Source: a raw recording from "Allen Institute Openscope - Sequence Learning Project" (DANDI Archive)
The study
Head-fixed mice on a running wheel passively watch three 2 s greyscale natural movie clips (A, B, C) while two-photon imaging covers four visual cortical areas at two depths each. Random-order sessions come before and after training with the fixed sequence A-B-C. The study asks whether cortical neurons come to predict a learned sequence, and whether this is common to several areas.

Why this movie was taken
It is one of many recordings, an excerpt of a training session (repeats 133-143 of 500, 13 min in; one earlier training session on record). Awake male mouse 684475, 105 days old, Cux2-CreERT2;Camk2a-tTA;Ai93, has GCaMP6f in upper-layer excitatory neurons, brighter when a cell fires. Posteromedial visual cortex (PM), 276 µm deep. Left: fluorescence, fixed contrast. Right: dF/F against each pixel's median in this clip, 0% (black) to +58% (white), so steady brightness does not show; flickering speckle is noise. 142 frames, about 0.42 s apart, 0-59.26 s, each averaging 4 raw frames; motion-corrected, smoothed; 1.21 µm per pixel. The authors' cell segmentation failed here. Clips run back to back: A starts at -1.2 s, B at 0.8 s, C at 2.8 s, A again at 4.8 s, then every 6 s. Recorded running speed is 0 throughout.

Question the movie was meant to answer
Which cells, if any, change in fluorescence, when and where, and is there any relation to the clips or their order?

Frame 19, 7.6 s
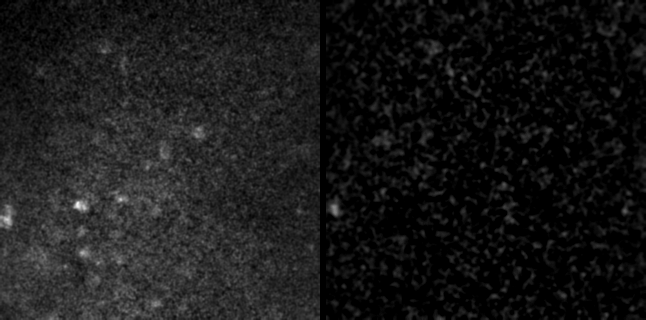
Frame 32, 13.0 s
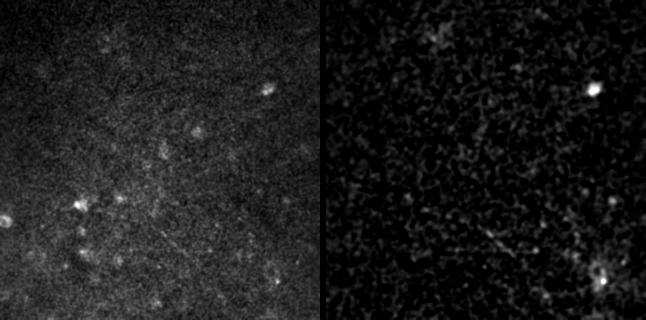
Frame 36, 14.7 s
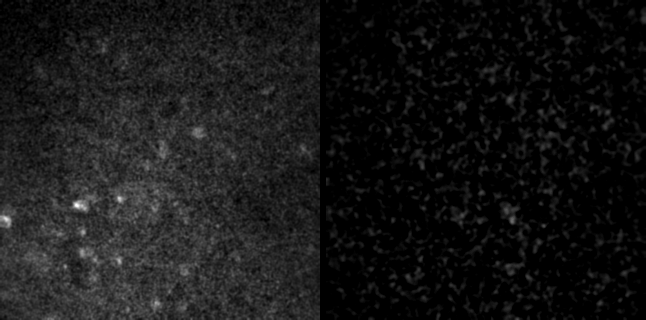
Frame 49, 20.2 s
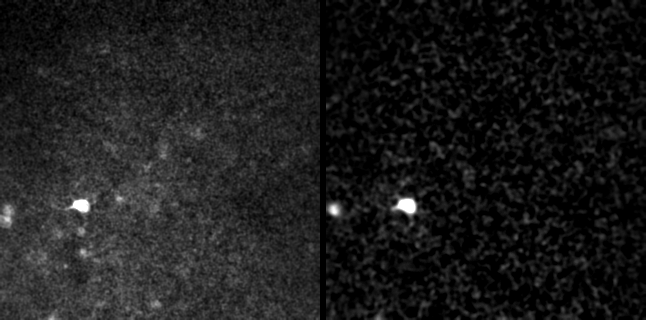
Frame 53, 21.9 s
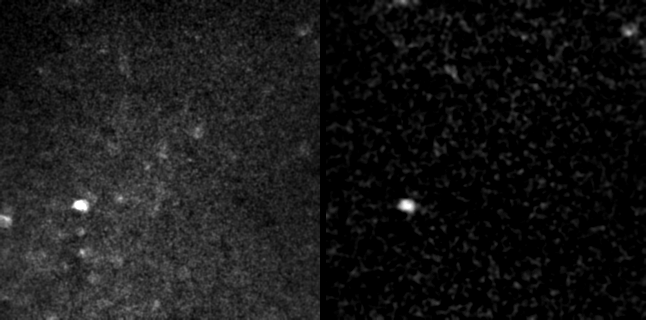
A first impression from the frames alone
A cell locked to early B responds on five passes running, then becomes mostly unresponsive. Seen: the cell rises 0.5-1.0 s into each of the first five Bs. It is at most faint in the sixth, absent in the seventh and eighth, strong again in the ninth and absent in the tenth, with one rise in mid-C at 52.1 s. The failures are not scattered evenly: five of five, then about one clear response in five. Inference: timing stays fixed while the probability of responding falls, which could reflect adaptation to a heavily repeated clip, a change in arousal, or slow focal drift. B always follows A here, so the effect of order remains open.

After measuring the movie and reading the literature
A clip-B neuron that answers only some showings
One neuron in a mouse's visual cortex brightened early in 6 of 10 showings of the same film clip, one of them faintly, and in 2 or 3 of 10 two days later; one minute is too short to say whether it was fading out.

What cannot be tested comes first. The cause of the failures is untested, because pupil, gaze and spikes were not available. The effect of order is untested, because the cell lies on the frame edge in the one random-order movie of this mouse. A lasting change in response probability needs all 500 repeats; this excerpt has 10 showings of B.

The first reader saw the pixels correctly. One dim PM neuron beside a steady bright cell exceeds z 3 early in 6 of 10 Bs (passes 1-5 and 9), is faint on 6, and shows nothing on 7, 8 and 10. Six of its seven upward crossings come 0.53-0.88 s after B onset; the seventh is in mid-C. Its locking score exceeds all 373 control regions. Resting level, shape and position are stable, so focal drift is unlikely.

The claimed step is weak. Five of five then one of five gives one-sided p=0.024, but cell and split were chosen after looking. With a free split p is 0.048, or 0.066 counting the faint pass; runs tests and the amplitude trend are not significant. With a stricter threshold pass 3 fails too and the run of five disappears. The largest responses are passes 4 and 5, and pass 9 is nearly as large.

Two days later the same cell gave 2 clear events in 10 Bs and one borderline, and none above z 3 outside B. Timing therefore persisted, with low reliability at a lower within-session repeat count. The cell was dimmer that day, and one extra training session had passed, so adaptation across days remains possible.

Shared gain is neither shown nor excluded: correlations with the evoked field are positive but not significant, and distant neuropil rises on passes 7 and 10 while the cell is silent. In a survey, this movie held no more clip-locked cells than chance, 2 against 1.4, while the LM and V1 movies held 11 and 13 against 2.3. The claim is therefore about this cell only.

Processing: averaging four raw frames limits timing to about 0.4 s and may hide single spikes, so a failure means no detectable rise, not no firing. Smoothing mixes light with the neighbour, but the upper part of the cell gives the same result. The one-minute excerpt could by itself create the look of a step.

Brief natural-movie responses with fixed timing and variable gain are known in V1 (PMC8397750), and dependence on state across areas is reported (PMC9481246). What is left as new is one PM example. No source paper was found.

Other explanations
1. Adaptation or habituation to clip B, about 10%. For: 5 of the first 5 against 1 of the last 5. Against: largest responses on passes 4-5, pass 9 nearly as large, no significant trend, low reliability on day 107 at a lower count. Caveat: day 107 had one more earlier training session, so adaptation across days is not excluded.

2. Arousal or eye-position change near 31 s as the sole cause, about 12%. For: known to alter responses; positive, non-significant correlation with evoked field signal. Against: little; zero wheel speed does not exclude it, and distant neuropil still rises on passes 7 and 10. No pupil or gaze data here.

3. Focal drift or motion, about 1%. Against: stable level, shape and position, pass 9 full size. No image stack was available.

4. Bleed-through from neighbour or neuropil, about 1%. Against: cell-shaped events, same result in the upper part, control regions. The neighbour's evoked signal does correlate with the cell (rho 0.81), which I read as light from the cell reaching the neighbour's region, because the peaks are smaller (up to about 7% against 69%); inferred.

5. Order effect, about 1% as a cause of the failures. B always follows A in both usable movies; time since A cannot be separated from B. Untested.

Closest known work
Nearest: PMC8397750 (opened): V1 neurons answer a repeated natural movie in brief episodes stable in timing and unstable in gain across weeks, with trial-to-trial variation. Same: fixed timing, variable size. Left as new: one more example, one PM cell, over a minute and two days.
PMC9481246 (opened): similarity between repeats of a natural movie depends on behavioural state, across areas. A candidate cause; population data with pupil.
PMC8397766 (opened): natural-movie responses drift across sessions; response gain correlates with pupil size (r=0.31). V1.
PMC10619982 (opened): 97.1% of AM-PM units are movie-tuned. Same area; spikes, a longer movie.
PMC7018721 (opened): single V1 cells vary across trials of natural images while the population is reliable.
PMC10849505 (not opened, seen): multi-day sequence learning in V1.
PMC4534383 (not opened, seen): shared multiplicative and additive variability.

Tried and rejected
Drift, motion, bleaching, saturation, duplicate frames, bleed-through: rejected.
Day-101 random-order movie: registration (0.76) puts the centre at x=-0.5; a five-pixel edge strip shows no event above z 3 in five Bs, but has no positive control, so it does not count.
Clip-locked cell survey with a fixed threshold: this movie 2 cells, against 1.4 by chance (range 0-3), so not above chance; a five-pass cell arose in 4% of shuffles. Day 107: 1 against 0.44. LM and V1 movies of other mice: 11 and 13 against 2.3 each (range 0-5). Its threshold reads this cell as '11.11...1.', missing the weak third pass, so the run of five depends on threshold.
Pass rates 6/10 here and 2/10 on day 107 do not differ significantly (p=0.17).
My earlier reading that pass 9 shows weak neuropil with a strong cell response is withdrawn: within noise.
Not analysed: PM movie 677038, opened only.

